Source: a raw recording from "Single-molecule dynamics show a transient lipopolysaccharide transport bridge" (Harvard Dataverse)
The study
The authors label one subunit at a time (LptA, B, C, D or E) of the machine that carries lipopolysaccharide from the inner to the outer membrane of bacteria (inferred to be live Escherichia coli), and film single molecules under different conditions.

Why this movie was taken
It is one of several recordings of cells carrying an arabinose-inducible LptC-LptA fusion protein; this is the control without arabinose, to compare with induced cells. Grey spots are fluorescently labelled LptB, the cytoplasmic ATPase of the inner-membrane complex (identity inferred from strain numbers; tag and dye unknown). Single panel, TIRF, so only the cell side next to the coverslip is lit; cell outlines are not shown. No stimulus during filming. 150 frames, 0.10 s apart, 0 to 15.2 s, the start of a 41 s recording. Spot-rich 30.7 µm square crop, enlarged 2x, 0.080 µm per pixel; lightly smoothed, static background subtracted, fixed contrast with the brightest objects saturated, no bleach or drift correction. Spots are diffraction-limited and can vanish by bleaching, blinking or leaving the lit zone; some may be dye on the glass. Brightness and spot counts cannot be compared between movies.

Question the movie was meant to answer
How do labelled LptB molecules move, or not, in cells where the LptC-LptA fusion has not been induced?

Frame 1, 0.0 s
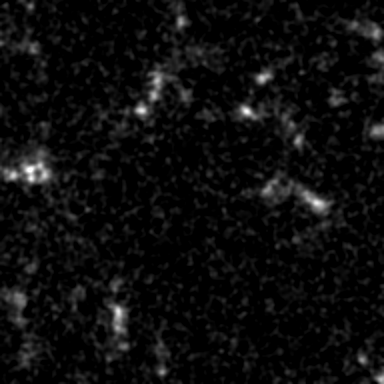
Escherichia coli builds lipopolysaccharide (LPS) at its inner membrane and must move it to the outer surface. In other work, an LptB dimer in the cytoplasm hydrolyses ATP to drive LptF and LptG, which pull LPS from the membrane and pass it to LptC; LptA then links LptC to LptD–LptE in the outer membrane, forming a protein bridge across the periplasm (PMC8727689). LptB's motion therefore reports on what it is bound to. LptB free in the cytoplasm should blur along the cell within one exposure, LptB in a free inner-membrane complex should wander, and LptB in a bridged complex should nearly stop: another inner-membrane protein, TolA, takes on the restricted mobility of outer-membrane proteins once linked to them (PMC5852019). The LptC–LptA fusion could alter bridging; here it is not induced, so the cells should rely mainly on their normal subunits, barring leaky expression.

At the start, labelled LptB lies in scattered compact spots and in elongated patches a few micrometres long, such as the pair at the lower edge of the close-up. The patches probably hold several molecules in one rod-shaped cell, or molecules that moved during the exposure, and the brightest cluster, at the left, may be a crowded cell or an aggregate. One frame cannot separate bridged from diffusing LptB, nor exclude dye on the glass; persistence and displacement will be the test.

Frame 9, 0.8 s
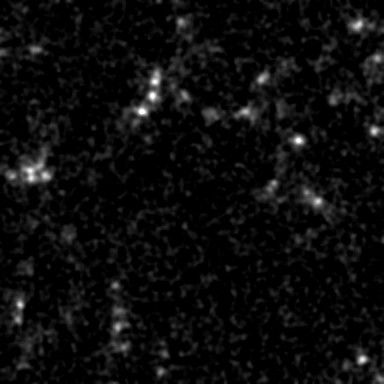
Labelled LptB appears to be in two states, one held in place and one moving within the cells. Several compact spots keep their positions within roughly 0.1–0.2 µm for 0.8 s, including the single spot mid-close-up, the one at the right edge of the close-up, and three in a row at upper centre. A membrane complex diffusing at 0.1 µm²/s, within the 0.05–0.40 µm²/s tracked for a simple inner-membrane protein (PMC4276291), would wander about half a micrometre in that time, so these LptB molecules are probably anchored, plausibly in complexes bridged to the outer membrane. The row spans about 3 µm, which fits one rod-shaped cell better than randomly stuck dye, though dye remains possible for isolated spots.

Meanwhile, fainter haze beside the fixed spots changes shape from frame to frame, as expected for LptB moving during each exposure. In the lower right patch of the close-up, a bright LptB focus, somewhat stretched in the first frame, stays within about 0.3 µm from 0.0 to 0.8 s and is dimming at the end. It jitters more than the fixed spots do, so it is probably loosely confined, not rigidly anchored.

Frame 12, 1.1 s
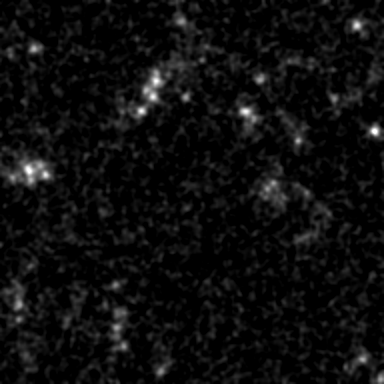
The contrast between held and moving LptB sharpens over these 0.3 s. In the lower right patch of the close-up, the compact focus present at 0.8 s is gone by 0.9 s, leaving a streak about 2–3 µm long and then shifting haze; the LptB patch beside it also loses its small foci and spreads. One membrane-bound complex should not smear that far in 0.1 s, so this is probably several mobile molecules, or LptB loose in the cytoplasm, which would diffuse much faster. Release of a held molecule, or its bleaching amid others already moving, could each explain the lost focus.

The mid-close-up spot behaves differently: it fluctuates by roughly 15% from frame to frame around a steady level and stays within about 0.1 µm of its position. A lone spot at the right edge of the field, which has no haze around it to suggest a cell, flickers by the same amount, so this is ordinary measurement noise and reports neither lost labels nor blinking. Holding LptB this steadily fits an anchored complex, but the lone spot shows that dye on the glass would look the same.

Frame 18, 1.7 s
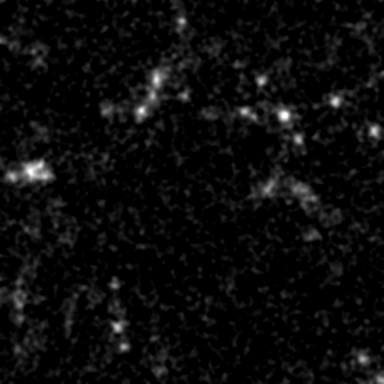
A labelled LptB molecule abruptly appears as a compact spot in one cell of the upper right. Only a faint streak, about 2 µm long, lies there at 1.1 s, ending at a small focus. From 1.4 s a second spot stands about 2.3 µm from that focus and stays within about 0.1–0.3 µm through 1.7 s. Capture of a diffusing inner-membrane complex would look like this, but so would a dye blinking on or a molecule entering the lit zone, and 0.3 s is too short to show that it is held.

The focus at the lower end brightens at 1.2 s without moving, while the lone spot at the right edge of the field dims in the same frame. Both excursions last one or two frames and are within their usual flicker, so brightness changes this brief say nothing about binding. Just beyond the upper right cell, a dim LptB site more than doubles in brightness at 1.6–1.7 s, a possible second arrival. Near the top right corner another LptB spot fades by 1.3 s, through release or bleaching. The row of held spots persists, while the lower right patches stay hazy and shifting, so both states continue.

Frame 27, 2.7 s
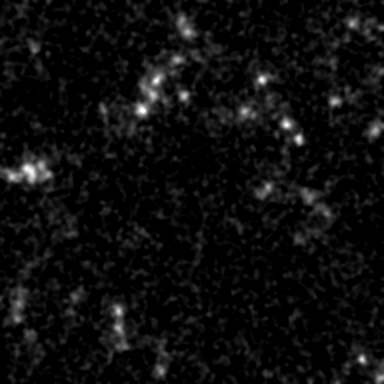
The LptB that appeared at 1.4 s in the upper right cell is not anchored: it creeps along the cell. It keeps within about 0.4 µm until 2.4 s while already edging toward its partner focus, and by 2.7 s lies about 0.4 µm nearer. The partner stays put, so this is not drift. Its motion corresponds to somewhat less than 0.1 µm²/s, within the range tracked for a simple inner-membrane protein (PMC4276291), so an unbridged inner-membrane complex diffusing slowly explains it better than capture; a loose or transient bridge remains possible. This gives the scene a slow-moving class of LptB, distinct from the haze that blurs within one exposure.

Other LptB stays anchored: the row of three at upper centre has now held for 2.7 s, strengthening the case for stable bridges, and the molecule that arrived just beyond the upper right cell has not moved since 1.7 s. Beyond the row, a further focus present from about 2.0 s remains in place through 2.7 s, through arrest or a dye blinking on. In the lower right patch, a focus condenses from a streak at 2.2–2.3 s and fades by 2.4 s, as expected for mobile LptB pausing briefly.

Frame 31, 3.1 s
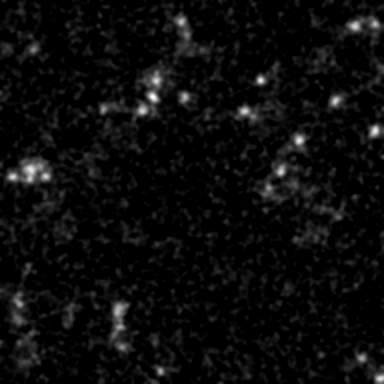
LptB turns over at some sites while neighbouring molecules stay held. In the upper right cell, the LptB that had shifted by 2.7 s pauses at its new position until 2.9 s, then nearly disappears by 3.0 s, while its partner stays fixed. Release or bleaching fits. A new focus about 2.8 µm beyond the partner is already faintly visible at 2.9 s, before that loss, then brightens in place through 3.1 s. It is therefore probably a different LptB, perhaps one captured from the mobile pool around it, though a dye blinking on remains possible.

The row of three has now held for 3.1 s, but the focus just beyond it fades by 2.9 s, so that stay was brief. Near the top right corner, LptB vanishes at 2.8–2.9 s and returns within about 0.4 µm at 3.0 s, joined by a neighbour at 3.1 s. Blinking could explain the return, so the earlier fading there need not mean permanent bleaching or release.

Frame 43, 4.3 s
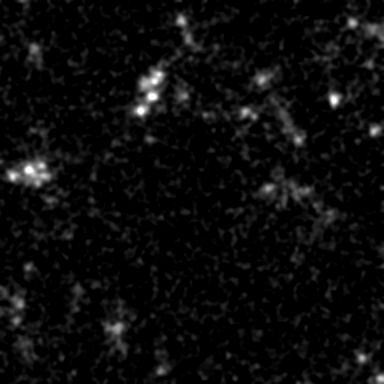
Labelled LptB stays held at some sites while other copies move through the same region. In the upper right cell, the long-lived partner focus keeps its place through 4.3 s, but a faint streak about 3–4 µm long now runs from it, and a weaker one along the same line shows at 3.5 s. Mobile LptB probably sweeps along the cell past one anchored complex.

The LptB focus about 2.8 µm beyond the partner jitters over about 0.4 µm, several times more than the fixed spots do. It weakens at 3.5 s, is bright from 3.6 to 3.8 s, weakens again at 4.0 s and is gone by 4.3 s. A complex confined to a small area, or loosely tethered, fits this better than a rigid bridge; the final loss could be release or bleaching.

The row of three has now held for 4.3 s, as expected of stable bridges. By 3.9 s another focus appears about 1 µm beside its upper member and brightens, through arrest or a dye blinking on. From 4.2 s the middle member brightens by roughly half without moving, so a second label probably lights up there. Just beyond the upper right cell, the LptB that arrived at 1.7 s is still fixed. The top right pair keeps blurring and re-forming, so LptB there is probably mobile.

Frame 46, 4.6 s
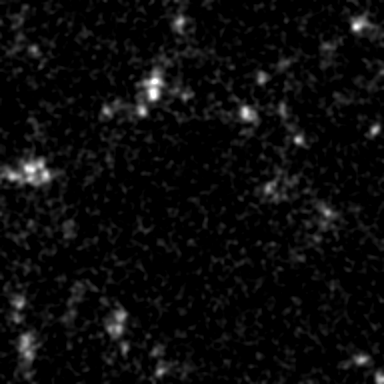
One firmly held LptB loses its signal without moving first. The bright compact spot just beyond the upper right cell, on the side toward the right edge, arrived at about 1.7 s and then stayed as still as any fixed spot in the field. It is at full brightness at 4.4 s, half as bright at 4.5 s, and gone at 4.6 s. A single intermediate frame is what one loss partway through an exposure would give, so it does not show two labels of an LptB dimer going in turn. The stay lasted about 2.7 s; release, or bleaching of an LptB still in place, could each have ended it.

In that cell the partner focus holds its position, while the streak beside it weakens and breaks up.

The row of three still marks held LptB. Its middle member remains about half as bright again as before, and the focus beside the upper member is still there, now merging with its neighbours. This crowding explains why the upper member seems to shift 0.3–0.4 µm toward the middle one; it is not evidence that an anchored LptB moved. At lower left, foci emerge within a hazy LptB patch at 4.5–4.6 s, through pausing or new fluorescence.

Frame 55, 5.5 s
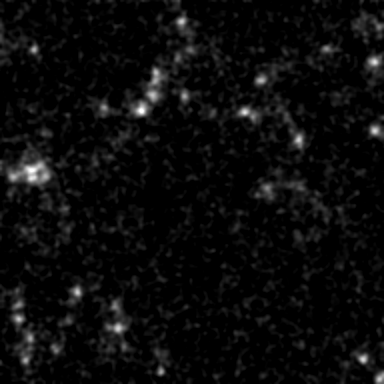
Both LptB populations persist, and the row of three now has the clearest evidence for holding: it has lasted 5.5 s. The lower member has kept a steady level throughout. The middle member drops back from its raised brightness to about its original level by 5.1–5.2 s without moving, so an extra label was probably present there for about 0.8 s and then was lost or left, while the first stayed. The upper site resolves into two foci about 0.7–0.8 µm apart at 4.7 s, and its side focus fades by 5.5 s after nearly 1.5 s. This supports separate LptB molecules lying close together. About 2.5 µm beside the row, a fainter focus also stays fixed throughout, plausibly another bridged complex.

In the upper right cell, the streak re-forms and breaks up repeatedly beside the stationary partner focus, so mobile LptB probably revisits this stretch.

Near the top right corner, a long-lasting bright LptB signal wanders over several tenths of a micrometre and gives way to haze by 5.3 s, through release or bleaching. A compact focus appears nearly 4 µm away by 5.4–5.5 s; linking the two would be guesswork.

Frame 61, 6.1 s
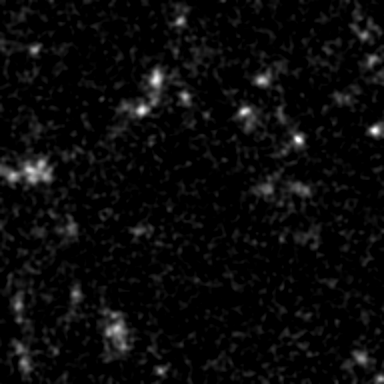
The row of three loses its middle LptB, an abrupt local event among molecules that otherwise hold. The site falls to the background left by its neighbours between 5.7 and 5.9 s and remains there at 6.1 s. The outer two and the fainter neighbour beside the row stay fixed, so whatever happened was local: release, bleaching or blinking. I would now claim continuous holding only for the outer sites.

In the lower left patch, a bright focus between 5.5 and 6.0 s combines two things. One LptB near the middle of the patch has stayed in place since the start, and mobile LptB repeatedly moves up against it, approaching from one side until 5.9 s and adding to its light. By 6.1 s the extra signal has spread into haze over 2–3 µm, while the fixed molecule is still there at its usual level. A mobile copy passing an anchored one fits better than one molecule being held and then let go.

Just beyond the upper right cell, an LptB focus appears at 5.7 s, dims in place at 5.8 s and is lost by 5.9 s. Visits this brief could be failed captures or blinks, and should not be counted as bridges.

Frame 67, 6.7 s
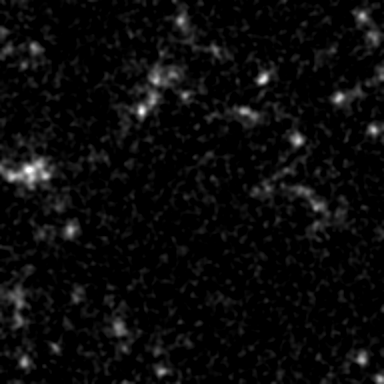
LptB keeps moving past held sites. The middle site of the row, lost by 5.9 s, stays at neighbour background apart from single-frame flickers, so no LptB has clearly come back there. A focus about 1.5 µm beside the upper member stands out by 6.4 s, then blurs, as expected of a short pause, and the site beside the upper member lights up again for about 0.2 s.

The LptB focus above the upper right cell stays put throughout. At 6.5 s it is dim and merges with a 2 µm streak, then is compact again within about 0.2 µm at 6.6 s; a one-frame dip of this size is within its usual flicker, so an anchored LptB with a mobile one passing is enough to explain it.

Toward the right edge, LptB becomes compact at 6.5 s and stays fixed to 6.7 s, a possible capture. Between the brightest cluster and the lower left patch, another LptB focus emerges at 6.1–6.2 s and keeps its place to 6.7 s, through arrest or a dye blinking on. In the lower left patch, haze thins around the LptB that has been fixed there since the start, so mobile neighbours have left or bleached.

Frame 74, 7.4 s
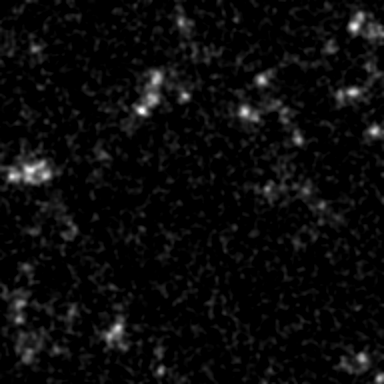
LptB lets go of one site toward the right edge and stops again nearby, so the possible capture there was short. The compact focus is haze at 6.8 s and stays diffuse to 7.1 s; a focus forms about 1 µm away at 7.2 s, then stays within roughly 0.3 µm through 7.4 s. Losing one hold and pausing at another would explain this, with a bridge failing or only loosely forming. A fainter focus near the first site at 7.4 s means two LptB molecules may be present, so a single path is not proven.

Above the upper right cell, the anchored LptB weakens into a streak at 6.8 s and is compact at the same place by 6.9 s. Mobile copies passing it explain the streak; the dimming itself is no larger than its ordinary flicker.

In the row of three, signal builds between the still-fixed outer members from about 7.0 s. At first it lies about half a micrometre from where the middle LptB had been, and about 0.3 µm from it at 7.3–7.4 s, at roughly half the earlier extra brightness. That favours a new, loosely placed arrival over the original molecule blinking back on.

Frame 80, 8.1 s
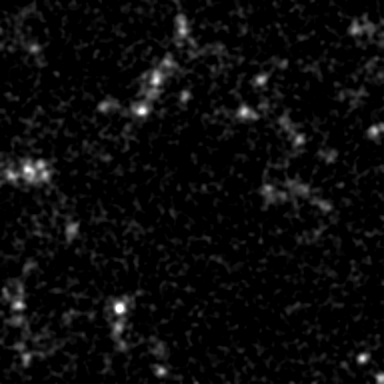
In the lower left patch, LptB goes from mobile to briefly settled, alongside two molecules that have stayed fixed there since the start. Mobile foci break up by 7.7 s and spread into a shifting streak 3–4 µm long at 7.8–7.9 s, as expected of LptB moving along a cell. At 8.0 s a bright focus forms at the other end, more than 2 µm from the last mobile focus, then keeps its place within about 0.1 µm to 8.1 s. A stopped molecule concentrates its light in one spot, so capture could explain this, perhaps by bridge completion. A dye blinking on is also possible, and 0.1 s cannot show a stable hold.

Toward the right edge, the LptB that stopped at 7.2 s stretches by 7.5 s and is only haze by 7.8 s, so this second pause was also brief.

In the row of three, the outer LptB sites still hold while the signal between them fades by 8.0 s, so that visit lasted about a second. Between the brightest cluster and the lower left patch, LptB is still in place, 2 s after it stopped. In the lower right patch, one LptB focus stays put as the haze beside it disappears, through mobile neighbours leaving or bleaching.

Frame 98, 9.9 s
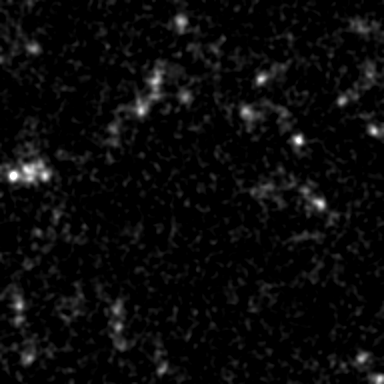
LptB toward the right edge now makes its longest stop there in recent seconds, so some pauses in the mobile pool become longer holds. LptB is compact there at 8.5–8.7 s, is lost for about 0.2 s, and from 9.0 to 9.9 s stays within about 0.2 µm, as still as the long-held spots. A streak runs beside it at 9.6 s without displacing it, as expected if mobile LptB passes an anchored complex. Bridge completion is plausible, but a dye blinking on is not excluded.

The apparent capture in the lower left patch at 8.0 s lasted about 1.3 s: the focus stays bright, peaks at 9.0–9.2 s, and is gone by 9.4 s. It wandered over about 0.3 µm, equivalent to roughly 0.06 µm²/s, so it was more likely a slow membrane complex than a rigid bridge.

The partner focus in the upper right cell and the row's outer two LptB sites still hold at 9.9 s. Between those outer sites, LptB appears beside the lower one at 8.4–9.7 s and near the old middle position at 9.3–9.7 s, then both go, so these were visits. Beyond the upper member, a focus about 1.8 µm away switches on and off at one place. The stop between the brightest cluster and the lower left patch ends by 8.3 s. In the lower right patch, LptB stays spread out until a focus stands out at 9.9 s, too late to judge.

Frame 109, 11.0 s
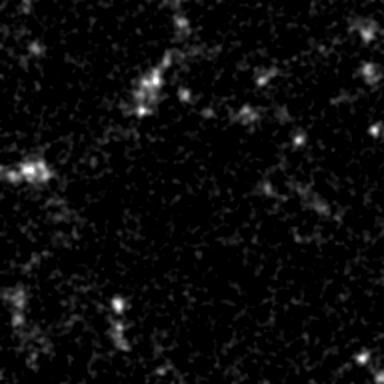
LptB holds end at two sites on the right side, so the long stop toward the right edge was not permanent either. That focus keeps its place from 9.0 to 10.7 s and is lost by 10.8 s, after about 1.7 s. A second, brighter focus, in the patch below the upper right cell, appeared at 9.9 s, wandered within about 0.4 µm, dimmed from 10.6 s and gave way to a faint streak by 11.0 s. Release is plausible for both, but bleaching that leaves only mobile neighbours visible would look the same.

The row's outer LptB sites still hold. The upper one resolves into two foci about 0.7 µm apart from about 10.2 to 11.0 s, the second lying within about 0.2 µm of where it was at 4.7 s. One molecule that blinks, or a place where LptB is repeatedly held, would each explain this.

In the brightest cluster at the left, at least five foci keep their positions within a stretch about 3 µm long, and only the end ones change beyond ordinary flicker. A cell crowded with held LptB fits, and a rigid aggregate is not excluded.

In the lower left patch, LptB brightens at the upper end by 11.0 s, close to where a focus stood at 8.0–9.3 s; renewed arrest or blinking could explain it.

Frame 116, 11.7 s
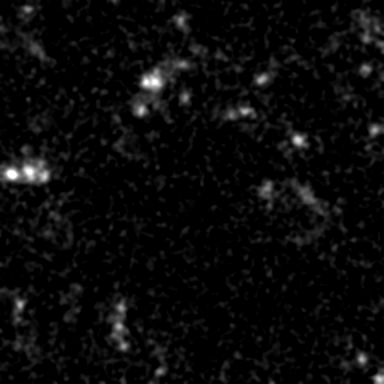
LptB continues to move past held copies, most clearly at the site between the row and the upper right cell's partner focus. Two LptB signals about 0.8 µm apart are fixed there, a bright one and a fainter companion, and both have kept their places from the start. At 11.7 s an extra signal appears about 1.1 µm away on the side opposite the companion, where there was almost none in the preceding frames. A mobile molecule approaching the anchored pair fits, although a dye blinking on is possible.

In the upper right cell, a streak at 11.1 s becomes a compact focus almost 3 µm from the partner at 11.2 s, then streaks again by 11.4 s. That pause is too short to count as a bridge. The partner focus stays in place; its dip at 11.5 s is of the one-frame kind seen at every fixed spot.

The row's outer sites, the second focus beside the upper one and the fainter neighbour hold. In the lower left patch, the upper focus that had brightened dims from 11.2 s without leaving, while the LptB fixed below it is unchanged, so mobile LptB probably still lingers at that end.

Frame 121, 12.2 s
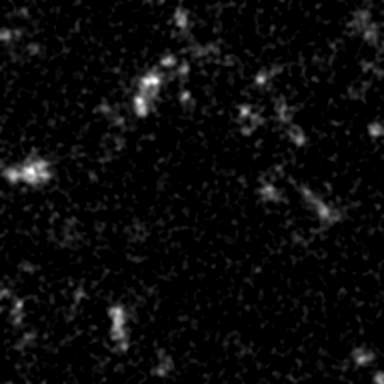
LptB keeps sweeping along the patch below the upper right cell, and may now be pausing at its far end. A focus at that end is visible at 11.8 s, is lost among haze at 11.9 s, and from 12.0 to 12.2 s stands about 0.4 µm away within roughly 0.2 µm, with a streak about 3 µm long leading to it. A short pause near the cell end, by a bridge forming or a local trap, would look like this; 0.2 s is too brief to call a bridge.

In the upper right cell, the partner focus holds its position while a mobile streak re-forms beside it from 11.9 s; its small dip in brightness is no evidence of a lost label. The anchored pair between this cell and the row also holds while the extra signal beside it comes and goes within about 0.4 s, ending by 12.1 s, which strengthens the passing-molecule reading.

The row's outer sites and the fainter neighbour still hold, and from 11.9 s a signal stands again beside the lower one, where LptB had visited before. In the lower left patch, LptB moves down from the upper end and merges into a streak over the molecule fixed below, so mobile and held copies share that cell.

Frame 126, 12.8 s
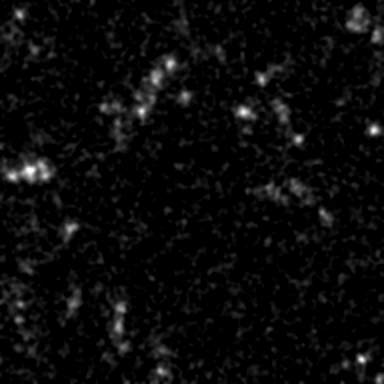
A labelled LptB stops in a region between the brightest cluster and the lower left patch that held only faint haze at 12.2 s. A focus forms there by 12.4 s and stays within about 0.2–0.3 µm through 12.8 s, at almost the same spot where LptB had stayed from 6.1 to 8.2 s. Repeated capture at a favoured place could explain this, but so could one anchored dye blinking, and no incoming path is visible.

In the row, both outer LptB sites still hold. The second focus beside the upper one, in place since 10.2 s, is lost at 12.5–12.6 s, while the upper one does not move; bleaching, release or blinking of a separate molecule fits. At the top edge of the field, an LptB spot that had kept its place since the start vanishes within two or three frames at 12.5–12.8 s. So sudden a loss after so long a hold looks like bleaching, though release would look the same.

In the patch below the upper right cell, the far-end LptB remains at one place to 12.8 s while haze shifts beside it, so the pause now looks real. In the upper right cell, LptB also stands near the end away from the partner, at the site of the 11.2 s pause, from 12.3 to 12.8 s.

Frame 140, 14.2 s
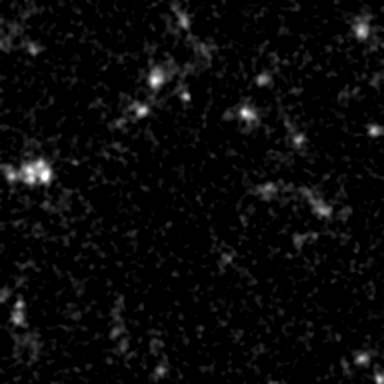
Several LptB molecules lose their places, each on its own schedule. The one that stopped at 12.4 s between the brightest cluster and the lower left patch held only briefly: by 13.0 s its compact focus is gone, leaving shifting haze. In the lower left patch, an LptB that had stayed fixed near the middle since the start disappears abruptly at 13.7–13.8 s, leaving haze and one dimmer fixed focus below; bleaching or release would each explain so sudden a loss.

In the row, the upper LptB site splits into two foci again at 13.0–13.5 s, the second within about 0.2 µm of its earlier place, before that second one is lost by 13.6 s. The upper site itself then dips by about a quarter and recovers, which is close to its usual flicker, so its hold is probably unbroken. Beyond it, an LptB focus about 1.8 µm away, fixed since 12.4 s, is lost at about 14.1 s. The lower site and fainter neighbour hold.

The anchored LptB between the row and the upper right cell keeps its place within about 0.1–0.2 µm while hazy signal shifts beside it, again suggesting mobile copies passing. In the patch below the upper right cell, the far-end LptB is still at its site 2 s after it stopped, so this pause has become a real hold.

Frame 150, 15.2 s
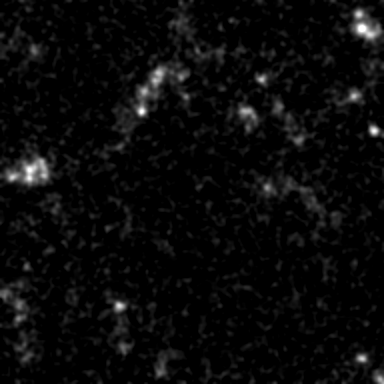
Mobile LptB again mixes with held LptB at the partner focus in the upper right cell. At 14.4 s a streak about 3 µm long leads to that site. By 14.7 s the streak is gone and the focus is compact, brightening through 15.0 s within about 0.1 µm. At 15.2 s it is dim and the streak is back. A mobile LptB pausing beside an anchored copy for a few tenths of a second, then leaving, fits this, although chance flicker of the anchored label with unrelated passing molecules remains possible.

In the lower left patch, an LptB focus emerges at the upper end by 14.5 s and stays within about 0.3 µm to 15.2 s, through arrest or blinking. In the patch below the upper right cell, the far-end LptB disperses at 14.6–14.7 s after about 2.5 s at one place, through release or bleaching. Near the top right corner a bright focus settles from 14.7 s and keeps within about 0.4 µm.

The row's lower LptB site still holds. The upper one splits at 15.1–15.2 s, but along a different line from before, and new signal stands near the row's middle, about 0.8 µm from the site lost at 5.8 s, so these are probably other LptB molecules passing. Without induction, then, long-held, briefly pausing and mobile LptB coexist, but only the long holds plausibly report stable bridges.

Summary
LptB is the cytoplasmic ATPase that powers LPS extraction. In other work its complex joins an LptC–LptA–LptD bridge to the outer membrane (PMC8727689), so LptB should stand still when bridged and wander when not. Three behaviours ran side by side for 15.2 s. Some LptB never moved: the row's lower site, the upper right cell's partner focus, and a site between them kept their positions to within about 0.1 µm, with only frame-to-frame flicker and no lasting dimming. Some crept: one LptB in the upper right cell moved 0.9 µm from 1.4 to 2.9 s, at somewhat less than 0.1 µm²/s, as an unbridged inner-membrane complex might. Some blurred along 2–4 µm within one exposure, as at 4.3, 7.8 and 14.4 s. Between these, LptB stopped for one to three seconds: just beyond the upper right cell (1.7–4.5 s), near there again (9.0–10.7 s), and at the far end of the patch below that cell (12.0–14.6 s). Old holds also ended abruptly, in the row's middle (5.8 s), at the top edge (about 12.5 s) and in the lower left patch (13.7 s). Release and bleaching could not be separated. No trend favoured either state, although total signal faded slowly.

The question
The movie answers this partly. Without induction, labelled LptB shows long-held, temporarily stopping and mobile behaviour. Holding is clearest at the row's lower site and the partner focus, present throughout. Mobility is clearest in the creeping LptB of the upper right cell and in streaks near held foci; nearby foci staying put excludes drift. The movie does not show that held LptB is bridged. A lone spot at the right edge of the field, with no sign of a cell around it, is just as still and steady, so dye on the glass would look identical. In a sibling recording of induced cells that shows cell bodies, 42 of 45 persistent spots lay on cells, so stuck dye is probably a minority, but that was not tested here. Nor does the movie give the fraction in each state, because mobile molecules overlap and blur. Whether the fusion changes any of this needs a quantitative comparison with the induced recordings.

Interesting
First, some LptB smears over 2–4 µm within 0.1 s, which for one molecule would need diffusion of several µm²/s, far faster than the 0.05–0.40 µm²/s tracked for a simple inner-membrane protein (PMC4276291). It could be LptB free in the cytoplasm, several membrane-bound copies blurred together, or partly cell autofluorescence. I lean toward free LptB, with low confidence. Millisecond exposures, unlabelled cells, and an LptB mutant unable to bind LptF–LptG would tell.

Second, LptB stops for about one to three seconds and then goes, and while stopped just beyond the upper right cell it is as still as the long-held spots. These could be short-lived bridges or local traps, though bleaching is a strong rival for how they end; my confidence is moderate that the stops are real and low on their cause. Dwell times in LptA- or LptD-depleted cells, compared with the dye's own lifetime, would test it.

Third, LptB returns to the same places. The focus about 0.7 µm beside the row's upper site appeared at 3.9–5.4, 10.2–12.5 and 13.0–13.5 s, and the site between the brightest cluster and the lower left patch at 6.1–8.2 and 12.4–12.8 s, each time within about 0.2–0.3 µm. Bridges may form at favoured spots, perhaps near LptD clusters, or one anchored dye may blink. I am fairly confident of the return, but not of its cause. Two-colour imaging of LptB and LptD with cell outlines would test it.

